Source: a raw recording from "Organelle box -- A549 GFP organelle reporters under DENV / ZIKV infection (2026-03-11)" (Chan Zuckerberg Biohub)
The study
Live human lung adenocarcinoma cells (A549), each well carrying one of six GFP-tagged organelle markers, were filmed on a spinning-disk confocal in two uninfected control wells, a dengue virus well and a Zika virus well. The collection lets organelles be compared across these conditions over time.

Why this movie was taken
It is one of 9 fields from the dengue well (C3) with GFP-tagged PNPLA2, listed as a lipid droplet marker. Nobody selected it for an event. Left panel: GFP, a maximum projection that may not span the whole cell depth, gamma 0.7, brightest parts may saturate. Right panel: label-free phase of the same field, one plane, so the panels need not show the same depth. There are only 4 frames, at 0, 6, 12 and 18 h after the first; filming began a few hours after virus was added, exact delay and dose not given. Scale 0.353 µm per pixel. Nothing marks which cells are infected; cells can move, divide or detach unseen between frames. Bleaching, drift and focus are uncorrected.

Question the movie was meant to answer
In a dengue-exposed well, do the amount and distribution of the PNPLA2-GFP signal, and the shape and number of cells, change or stay the same over 18 h?

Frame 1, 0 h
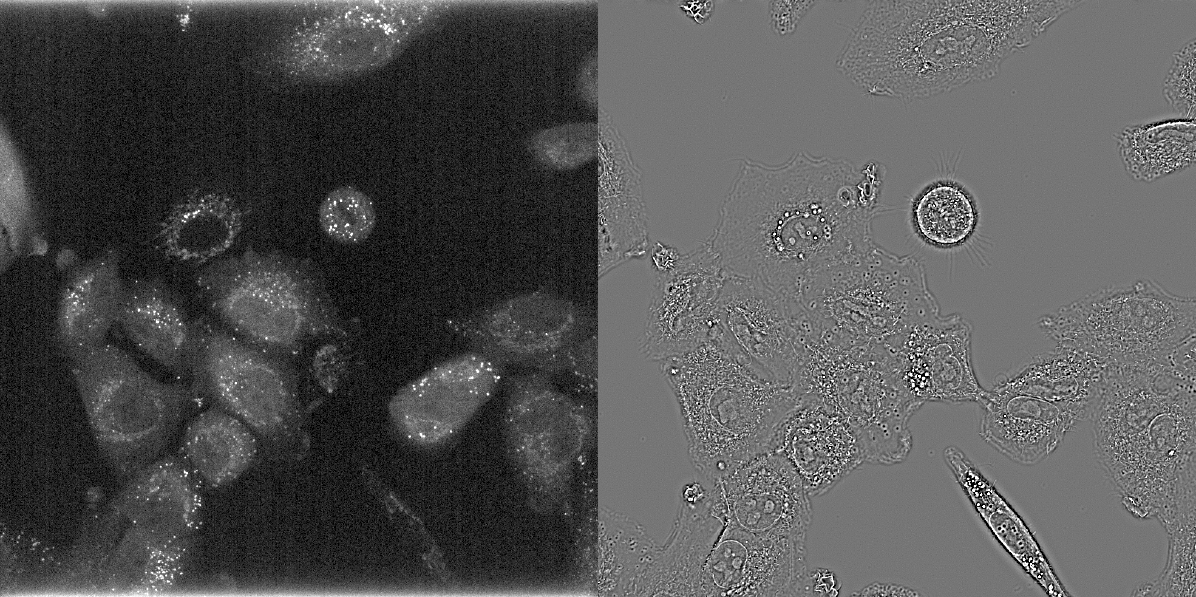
These A549 cells, from the lung epithelium, store neutral fat in lipid droplets: triglyceride cores made at the ER and coated with a phospholipid monolayer. PNPLA2 (ATGL) makes the first cut in triglyceride, freeing fatty acids that mitochondria can burn or membranes can reuse. It moves between cytosol and droplet surface, so the GFP puncta probably mark enzyme on droplets rather than fat content itself. In other work, dengue virus, which replicates on remodelled ER membranes, has been linked both to droplet build-up, in leukocytes and macrophages (PMC11051834), and to lipophagy that consumes droplets, in hepatocytes (PMC8175637); this well asks whether either shift appears.

At this point, hours into exposure, most cells look healthy: they are flat, spread and joined in loose islands, with intact nuclei. Most hold PNPLA2 in two pools, a diffuse haze that includes the nuclear region and small puncta, often clustered to one side of the nucleus. Expression varies between cells. Two spread cells in the island lack the haze and show only grainy perinuclear signal, perhaps low expression plus autofluorescence; both carry large refractile bodies beside the nucleus. A slender spindle-shaped cell is similarly faint. An isolated round cell, still tethered by fine retraction fibres and rich in puncta, could be entering mitosis or detaching. None of this identifies infected cells.

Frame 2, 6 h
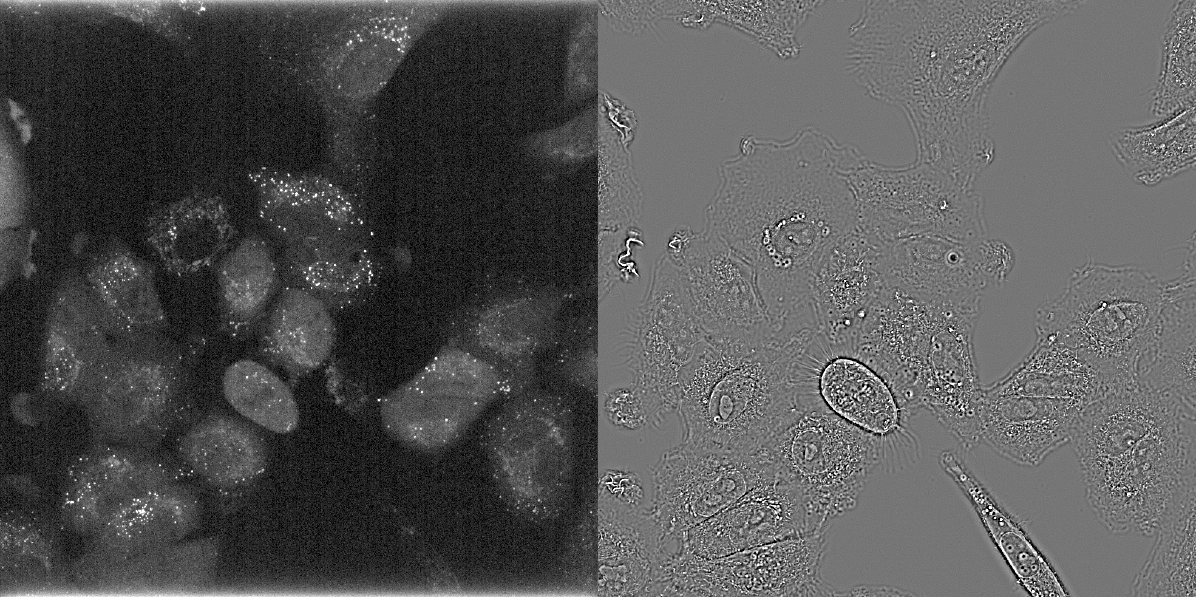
The dengue-exposed cells are still attaching, moving and apparently cycling, with no general cell loss. The isolated round cell is gone; beside its former site lie two flat, neighbouring cells, both rich in PNPLA2 puncta like the round one. It therefore probably divided and its daughters respread, sharing out its droplets, which favours mitosis over detachment, though the division itself fell between frames.

Within the island, another cell has rounded into an oval held by retraction fibres. Its haze is smooth and brighter, with few puncta, probably because rounding stacks the cytosol into a thicker profile rather than because it made more enzyme. It may be entering mitosis, but no chromosomes are resolved and early detachment remains possible.

PNPLA2 still occupies both pools, and puncta vary from cell to cell without a shared rise or fall: their density stays near 23 per 1,000 µm² of cell area. The first haze-free cell keeps its grainy ring. Most of the large refractile bodies around its nucleus have no matching bright coat, although one small cluster of bright spots lies against a few of them. No infection effect is evident yet.

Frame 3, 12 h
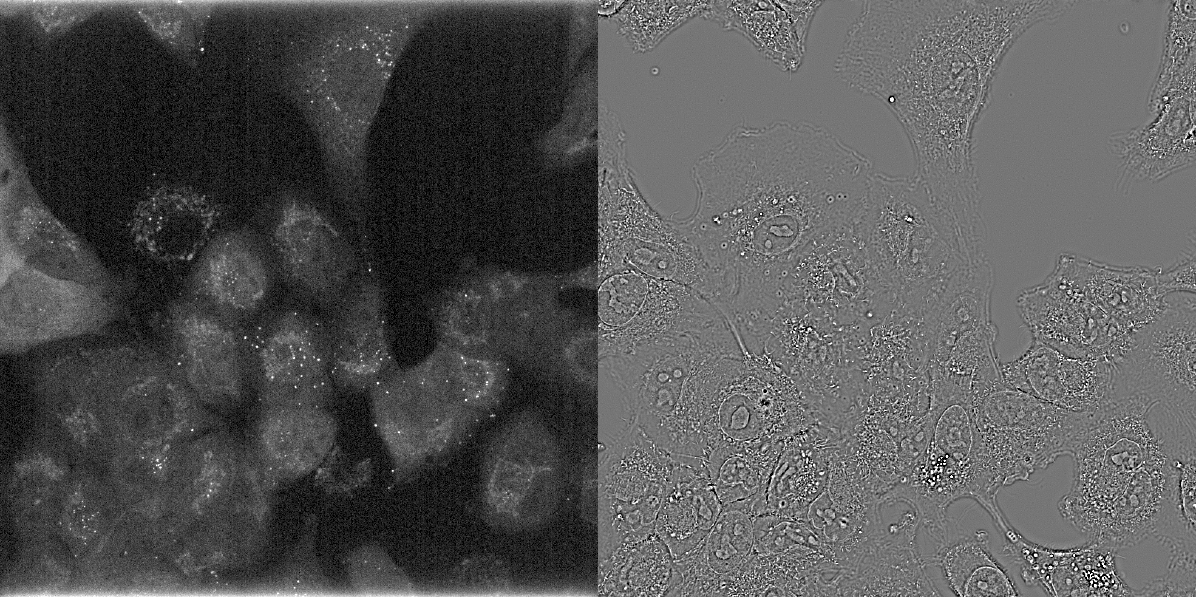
Across much of this dengue-exposed island, PNPLA2 has shifted away from bright puncta. Their density has halved since 6 h, from about 23 to 11 per 1,000 µm² of cell area, while the haze has not dimmed. Cells that held dense clusters, including the likely daughters' neighbourhood and the crowded lower island, now show fewer, fainter spots, with a soft reticular texture around some nuclei. A few cells keep sharp puncta and the first haze-free cell's grainy ring remains crisp, so bleaching or defocus alone is an unlikely explanation, though local focus may contribute.

The cells may have consumed droplets by lipolysis or lipophagy, or the enzyme may have left droplets that persist; granules remain in phase, but their identity is unknown. Two other fields of this well also lose puncta over these hours, whereas three fields from two uninfected wells do not. Dengue-linked lipophagy would fit, but so would nutrient depletion or another difference of this one well, extra PNPLA2 activity or cell exchange.

The oval cell is no longer rounded. It probably respread, perhaps after division, though its descendants cannot be traced. Cells have moved closer together, and bright-haze cells have spread in from one side. No widespread death is evident.

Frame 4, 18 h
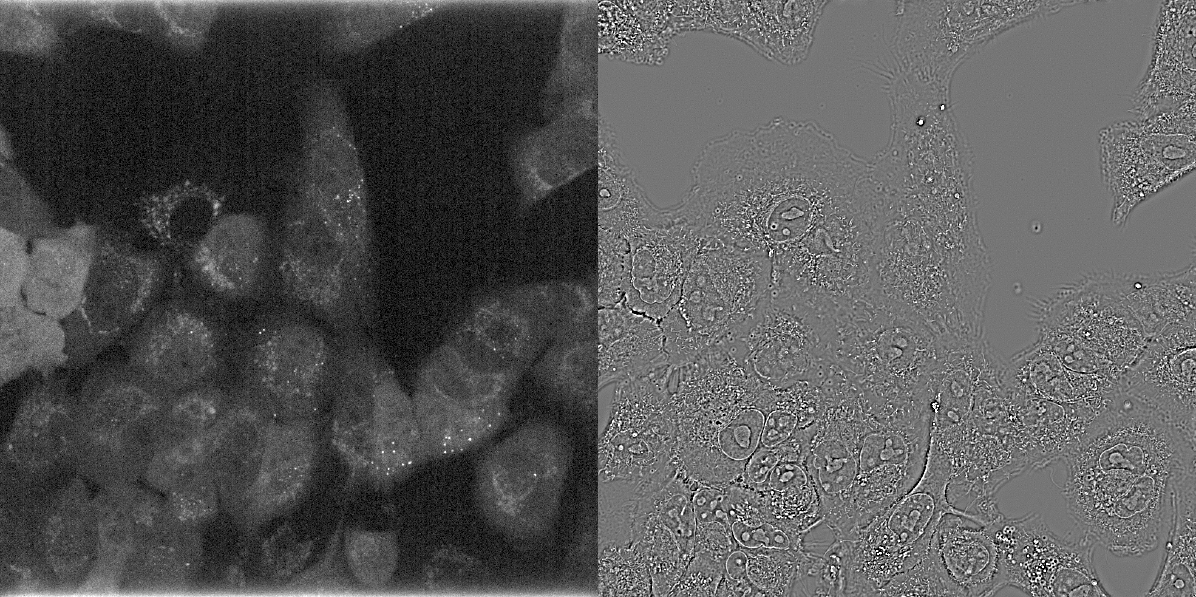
The island continues to lose bright droplet-like PNPLA2. Punctum density falls again, from about 11 to 6 per 1,000 µm² of cell area, while the haze holds steady. The loss is broad but uneven: the central cell's scattered bright spots have become finer and fewer, its neighbours show granular clusters beside the nucleus, and elongated and right-hand cells keep some sharp puncta. That favours droplet turnover or enzyme redistribution running at different rates in each cell over a synchronous switch. The haze-free cell's grain is slightly weaker too, so focus may add a little.

The bright-haze cells beside the island, spread with soft edges at 12 h, have been replaced by compact, sharp-bordered cells with dark seams between them and a scalloped nucleus in one. They may be the same cells drawn together by crowding, but the field edge cuts them and their haze is only modestly brighter. Bright-haze cells in an uninfected well also end up tightly packed with dark gaps between them, so this need not be viral injury; neither blebbing nor nuclear fragmentation is clear.

The grainy ring persists in haze-free cells, so similar perinuclear texture elsewhere may be partly autofluorescence. Over the whole 18 h, three fields of this well lose about 70% of their punctum density; three uninfected fields range from no loss to about half. A dengue effect is possible, but one well and no infection label cannot establish it.

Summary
A549 cells store triglyceride in lipid droplets, and PNPLA2 moves between cytosol and droplet surface to release fatty acids. Both pools persisted throughout, but the punctate pool shrank. At 0 h most spread cells held puncta over a diffuse haze, and an isolated round cell was rich in puncta. By 6 h two flat, puncta-rich neighbours lay near its former site, probably its daughters, although division was not seen. Another cell had rounded, with smooth haze and few puncta, and by 12 h no rounded cell remained there. Punctum density was steady to 6 h, halved by 12 h and fell again by 18 h, while the haze did not dim; droplets may have been consumed or the enzyme may have left them. The loss was broad but uneven, some cells keeping sharp puncta. A bright-haze group at the island's edge became compact and sharply bordered. The island grew more crowded, with no widespread rounding or detachment.

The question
The movie answers partly. The PNPLA2-GFP distribution changes: bright puncta number about 23, 23, 11 and 6 per 1,000 µm² of cell area at 0, 6, 12 and 18 h. The haze per cell area stays level or rises slightly, so bleaching does not explain the loss; total protein per cell remains uncertain because thickness, expression and cell exchange affect intensity. GFP-bearing cells cover more of the field (about 45% at 0 h, 64% at 18 h), and cell number appears to rise, most clearly from 6 to 12 h, through probable division, migration or both. Cells round and respread (0 to 12 h), and the edge group compacts (12 to 18 h), while most others stay flat and attached. Two other fields of this dengue well lose puncta similarly (about 70% over 18 h), against losses of none to about half in three fields from two uninfected wells. This is suggestive, but one dengue well, possibly overlapping fields and no infection label mean that dengue cannot be assigned as the cause.

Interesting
1. The brightest edge cells carry much diffuse PNPLA2 but few distinct puncta, most strikingly at 18 h. High lipase levels might drain droplets, or haze might hide puncta; the cells may be a high-expressing clone. Similar bright, smooth cells occur in uninfected wells, so infection is not needed to explain them. Low confidence. Test with a neutral-lipid dye against GFP level, with and without an ATGL inhibitor such as atglistatin.

2. At least two spread cells lack the haze, as do some cells in an uninfected well, and show only grainy perinuclear signal. Both carried large refractile bodies at 0 h. In one these are largely gone or dispersed by 12 h while its ring persists; in the other a packed cluster looks sparser at 6 h, and a similar cluster lies nearby at 12 h, so the single phase plane may explain part of this. The bodies may be vacuoles or large droplets, and the ring autofluorescent lysosomes; the identities are guesses. Test with LysoTracker, lipid dye, phase z-stacks and untagged cells.

3. The two rounded cells differ: one punctate at 0 h, one smooth at 6 h. Cells may enter division with unequal droplet stores, passing the difference to their daughters. Low confidence, as mitosis is unconfirmed. Test with a DNA dye, lipid dye and imaging every few minutes.

